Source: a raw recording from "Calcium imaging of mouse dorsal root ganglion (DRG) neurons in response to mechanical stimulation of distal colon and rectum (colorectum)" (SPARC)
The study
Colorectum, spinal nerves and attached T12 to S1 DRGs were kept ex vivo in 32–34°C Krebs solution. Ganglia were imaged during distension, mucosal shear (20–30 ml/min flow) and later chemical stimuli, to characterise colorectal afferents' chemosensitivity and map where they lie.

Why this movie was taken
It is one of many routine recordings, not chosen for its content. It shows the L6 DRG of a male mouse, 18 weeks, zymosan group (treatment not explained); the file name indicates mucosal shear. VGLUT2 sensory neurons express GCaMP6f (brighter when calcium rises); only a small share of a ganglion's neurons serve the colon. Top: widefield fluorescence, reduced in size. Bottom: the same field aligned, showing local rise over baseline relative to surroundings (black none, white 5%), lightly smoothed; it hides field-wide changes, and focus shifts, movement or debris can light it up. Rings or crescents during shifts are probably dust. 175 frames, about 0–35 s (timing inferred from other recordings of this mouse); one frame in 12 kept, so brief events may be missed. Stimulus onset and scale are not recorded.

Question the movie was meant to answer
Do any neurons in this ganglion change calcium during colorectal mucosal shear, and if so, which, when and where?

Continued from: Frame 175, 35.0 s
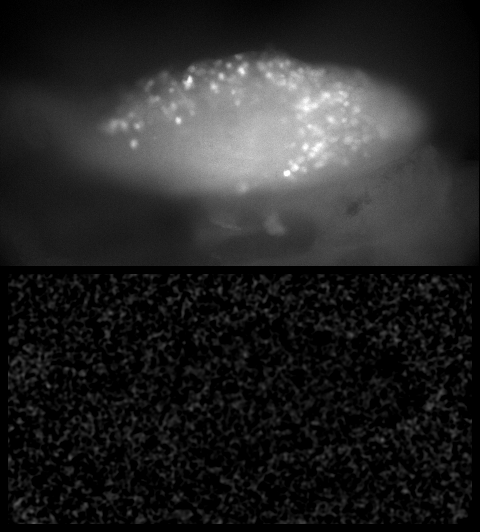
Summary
The L6 ganglion holds the somata of sensory neurons. Force on a colorectal ending should open mechanically gated channels and send spikes to the soma, where calcium enters through voltage-gated channels and brightens GCaMP6f until clearance restores rest.

The whole field dims in one step at 5.8 s and brightens again at 28.0 s, with a small jolt each time. Similar steps bracket stimulus-length epochs in other recordings of this ganglion, so flow was probably on for these 22 seconds. The ganglion is quiet beforehand, apart from faint signals best explained by noise or movement. A first neuron, in the dense group, begins at 7.4 s, peaks about 16% above rest near 11.5 s, eases, nearly falls silent at 22.5 s, then fires again until just after 28 s. A second, at the lower edge, gives two brief, matching transients from about 14.5 and 27.2 s. A third, inside the margin, rises and falls at about 15.3–18.5 s. A fourth, at the dense group's upper outer edge, fires in repeated bouts from about 6.6 s, strongest at 28.2 s. A fifth, beside the brightest marginal soma, rises from 16.1 s, declines slowly and fires again at 32–34 s. The ganglion ends close to rest.

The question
Largely answered. Four neurons almost certainly change calcium, and a fifth very probably does: the first in the dense group (7.4–22.5 and 22.7–30 s), the second at the lower edge (14.5–17.5 and 27.2–30.4 s), the third inside the soma-rich margin (15.3–18.5 s), the fourth at the dense group's upper outer edge (bouts from 6.6 to 22 s, weakly at 25.5 s, and 27.4–30 s) and the fifth beside the brightest marginal soma (16.1–25 s and 32–34 s, with smaller rises between). The frame at 17.3 s shows the first, third and fifth; 28.2 s shows the first, second and fourth. Compact, stationary signals changing in different directions argue against shared movement. The first and fourth start soon after the probable onset of flow and fall silent after its probable end, so shear is the likely cause in both. It is less certain for the second, third and fifth. The flow times are inferred from a change in light, and there is no flow-free control.

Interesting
1. The first neuron stays high for many seconds, whereas the second fires brief bursts that decay over about 1.8 s. They could be slowly and rapidly adapting afferents, or cells with different intrinsic excitability. The second also fires once before the first step in a distension recording, so some of its bursts are probably spontaneous. Timed flow steps, no-flow controls and blocking conduction in the nerve would separate these.

2. In the same ganglion's two distension recordings, the fourth neuron brightens in both, most strongly near the last step, and the first follows the steps in one. The third and fifth show nothing comparable in either. Earlier work calls afferents that answer shear only mucosal, and those that answer shear and all distension levels muscular-mucosal [PMC6513768]. The third and fifth could be mucosal, and the first or fourth muscular-mucosal, but focus may differ between recordings and confidence is moderate to low. Repeated trials at a fixed focal plane would test it.

3. The responders are inconspicuous at rest; the second is nearly invisible until it fires. The brightest somata themselves show no convincing transients. Responders may have low resting calcium or little indicator; bright cells may be healthy but unstimulated, or calcium-loaded. I am fairly sure of the pattern. High potassium, then ionomycin, would test responsiveness and indicator range.

